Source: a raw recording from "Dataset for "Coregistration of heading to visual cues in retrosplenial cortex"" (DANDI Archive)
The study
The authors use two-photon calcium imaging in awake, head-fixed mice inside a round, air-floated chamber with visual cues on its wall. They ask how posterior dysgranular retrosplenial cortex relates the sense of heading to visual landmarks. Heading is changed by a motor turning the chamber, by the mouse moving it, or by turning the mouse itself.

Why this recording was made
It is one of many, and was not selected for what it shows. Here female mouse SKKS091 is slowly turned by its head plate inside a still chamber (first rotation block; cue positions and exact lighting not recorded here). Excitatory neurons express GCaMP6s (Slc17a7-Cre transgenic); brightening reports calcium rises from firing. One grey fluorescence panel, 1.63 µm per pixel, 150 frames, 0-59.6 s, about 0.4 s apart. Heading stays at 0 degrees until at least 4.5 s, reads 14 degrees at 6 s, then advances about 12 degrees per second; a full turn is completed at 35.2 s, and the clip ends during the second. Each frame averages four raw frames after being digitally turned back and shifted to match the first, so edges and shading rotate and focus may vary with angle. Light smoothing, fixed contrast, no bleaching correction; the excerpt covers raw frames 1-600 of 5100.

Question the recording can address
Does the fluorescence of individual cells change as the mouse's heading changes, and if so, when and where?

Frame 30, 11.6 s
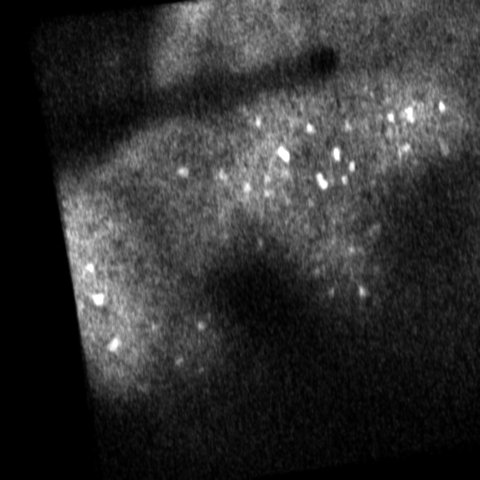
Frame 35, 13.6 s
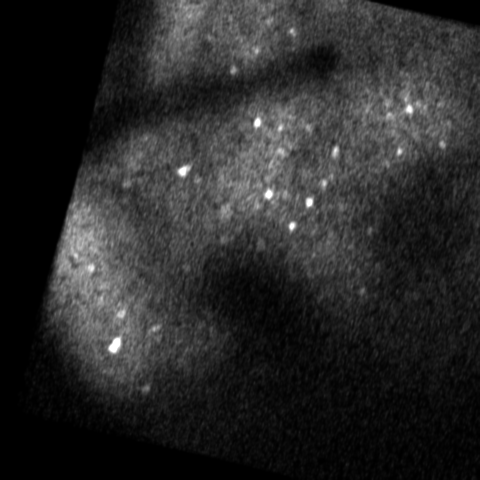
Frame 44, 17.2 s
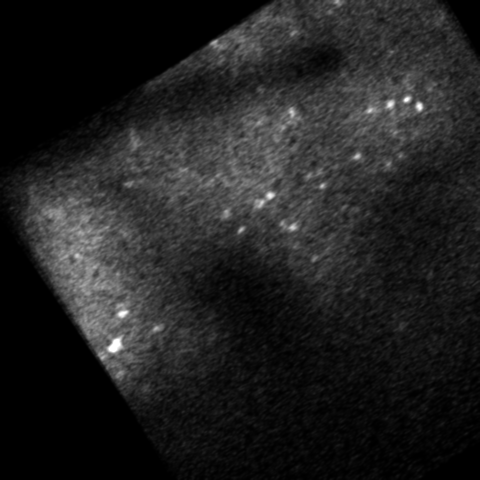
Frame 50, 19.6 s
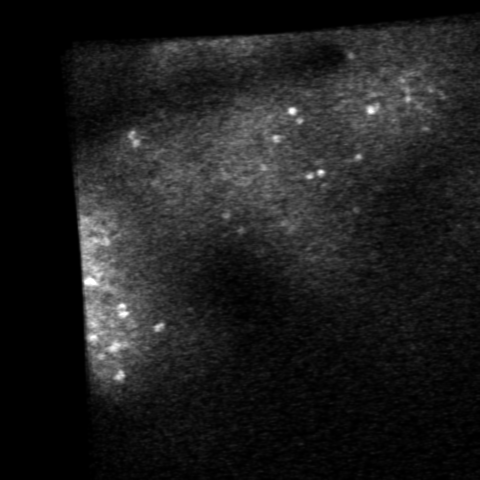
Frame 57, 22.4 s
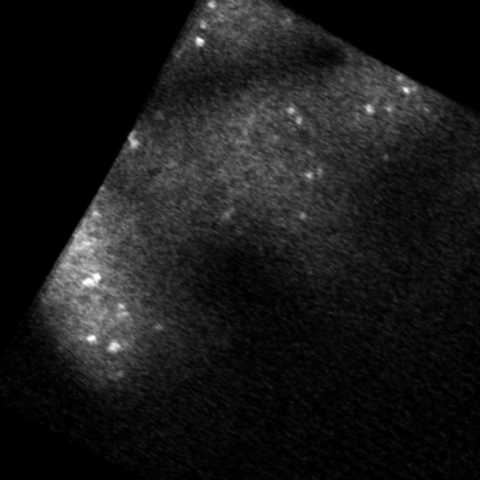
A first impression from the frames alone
Heading and imaging depth coincide once, near 70 degrees, giving a repeat test the summary says is missing. Seen: many neurons lit at 11.6 s (about 81 degrees) sit within a small offset of neurons lit at 40.8 s (about 67 degrees). They include at least six in the middle group and the brightest far-patch cell. Inference: if depth is mirrored about 26 s and one turn takes about 30 s, the mirrored time and the same-heading time cross near 10.8 and 41.2 s. This one narrow window therefore approximates the same cells at the same depth and heading. Most middle cells return there, while several bright cells beyond the vessel's blunt end and the lower far-patch cell do not. The summary's claim that no set is imaged twice at one heading and depth looks too strong. A match here still cannot separate heading from depth, but a mismatch between neighbours is informative.

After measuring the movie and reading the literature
Same cells, same depth, same heading, once
As the mouse was slowly turned, the imaged layer of brain slid in depth, and only once in the clip, about 11 and 41 seconds in, did the same tissue come back into view at the same heading; 12 of 15 bright cells from the first visit were seen again, but 8 of 21 bright cells of the second visit had been dark throughout the first pass.

Two tests could not be made: depth has no z-stack to calibrate it, and there is only one pair of passes. The heading test also lacked a working positive control.

When a mouse is turned under a fixed objective, cells can brighten because they fire or because the focal plane slides onto them. The reader proposed that one short window, around 10.8 and 41.2 s, escapes part of that ambiguity because depth and heading both coincide. That holds.

I hid bright somata and compared only vessels and neuropil texture between frames. Tissue seen before about 26 s comes back in reverse order afterwards, except before about 9.6 s, where the mirror fails. This path crosses the same-heading line once in the clip, near 70 degrees, at similarity 0.66 against a median of 0.15 along that line. With every soma candidate and the big vessel hidden, similarity is 0.60 (0.57-0.64), slightly above frames 1.2 s apart within a turn. A tissue-free corner gives 0.12 there, but similar values at other late times.

Here 12 of 15 strong first-turn cells are seen again, including the brightest far-patch cell. Pairs at matched depth but headings 52 to 85 degrees apart repeat about as well; equal heading with unequal depth does not. The repeats are therefore explained by seeing the same plane, as the reader warned. I cannot claim that heading is absent: the same measure saw none in a fixed-head chamber-rotation movie either.

The mismatches are the informative part. Eight of 21 strong second-turn cells stay dark through the whole first sweep, and 2 of 15 the other way. Five of the eight are lit for about 39.2-42.0 s, depths the first sweep also crossed. Ordinary turn-to-turn variation in firing is the likeliest cause; it is not tested. A slab of unmatched depth remains possible, because several of these cells switch on and off together and some first-turn-only cells proved to be slips.

One of three other head-turning movies has such a crossing (rec_16005714, 12.4/43.2 s). There about 90% of strong cells repeat, and only 2 of 117 are dark in the other sweep, which speaks against mismatching cells being general. Two movies never meet the same tissue at the same heading, so the crossing is a coincidence of drift.

Frame averaging blurs timing by about a second but cannot create the peak; the 60 s excerpt limits 'once' to this clip. The paper's Methods describe in-plane de-rotation, and I found no depth check in the passages read. Tracking depth from vessels is established (PMC7318612). This is a usable internal control and a caution, not new biology.

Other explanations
1. Same heading alone makes frames look alike (crop, shading, scan lines). For: dark-corner correlation is 0.12 at the crossing. Against: it is 0.09-0.11 at other late times too; away from the crossing same-heading tissue C falls to about 0.1; two recordings have no peak. About 0.03.
2. Depths only roughly match, so the mismatched cells lie in an unsampled or locally shifted slab. For: several appear and vanish together at 39.2-42.0 s; 2 of 117 at the other crossing against 8 of 21 here; several first-turn-only cells proved to be slips. Against: C exceeds that of frames 1.2 s apart; turn 1 sweeps continuously through the bracketing depths; cells are visible 2-4 s; neighbours return; equal heading should give equal head tilt (inference). About 0.25 for most mismatches.
3. Matched positions are different cells at one x,y. Against: 2 expected by chance against 23. About 0.03 for the set; single weak matches may be wrong.
4. Matches reflect heading coding. Not shown. The test has no working positive control: in the fixed-head rotation movie soma similarity is flat (0.505 at 0-20 to 0.516 at 135-181 degrees), with strong-cell repeats 859/1191 at 0 and 692/985 at 180 degrees. Heading coding is neither supported nor excluded.
5. Resting brightness, not firing, explains the repeats. Not separable here; about 0.5 for a sizeable share of matched cells.

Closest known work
PMC7318612 (opened in passages), nearest: z-motion in two-photon imaging creates false intensity changes; z is estimated per frame from dye-filled vessels and a reference volume, and each ROI is corrected. Same: activity-independent structure tracks depth. Differs: synapses in visual cortex during locomotion, calibrated z, no head turning. Left as new: only the specific same-depth, same-heading pairs in this dataset and their cell counts.
PMC10082791 (opened): the source; heading tuning kept between head and chamber rotation for matched cells. Differs: no depth test found.
PMC6029848 (not opened, abstract only): head-restrained mice allowed horizontal rotations in virtual reality; context only.
PMC12214772 (not opened, abstract only): brain motion confounds fluorescence in moving animals; context only.

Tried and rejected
- Heading term after accounting for texture, four movies: beta -0.029, -0.025, -0.043 and 0.022; none is positive beyond shifted-heading nulls.
- Fixed-head movie as positive control for heading: none detected (beta -0.003), so the null is uninformative about sparse tuning.
- First soma mask was too permissive over bright neuropil; replaced, then tested with a strict union mask.
- Apparent turn-1-only cells (347,127), (361,249) and (262,95) appear in turn 2 at 42.8 s and (257,123) at 37.2 s: slips, not true mismatches.
- Hand-picked turn-2-only cells (324,185), (309,205) and (227,209) are lit in turn 1 at nearby times and were dropped. The hand-picked eight were replaced by a systematic count, also 8 of 21; one of these, (61,205), is marginal (0.46 against the 0.5 limit).
- Null for that count: random positions stay below 0.5 in 78-80% of cases, so 'dark' is the default for an empty spot and the count is informative only because these are real lit cells in the other turn.
- Searches for derotation or rotating-mouse depth problems found no direct precedent.
- Processing: each frame averages 4 raw frames after de-rotation and I averaged 3 more (1.2 s). This blurs timing by about 1 s and could merge nearby depths, but cannot produce a peak at one heading only or cells absent for 11 s. The 60 s excerpt of a longer recording is why only one crossing can be seen: 'once' applies to the clip alone.

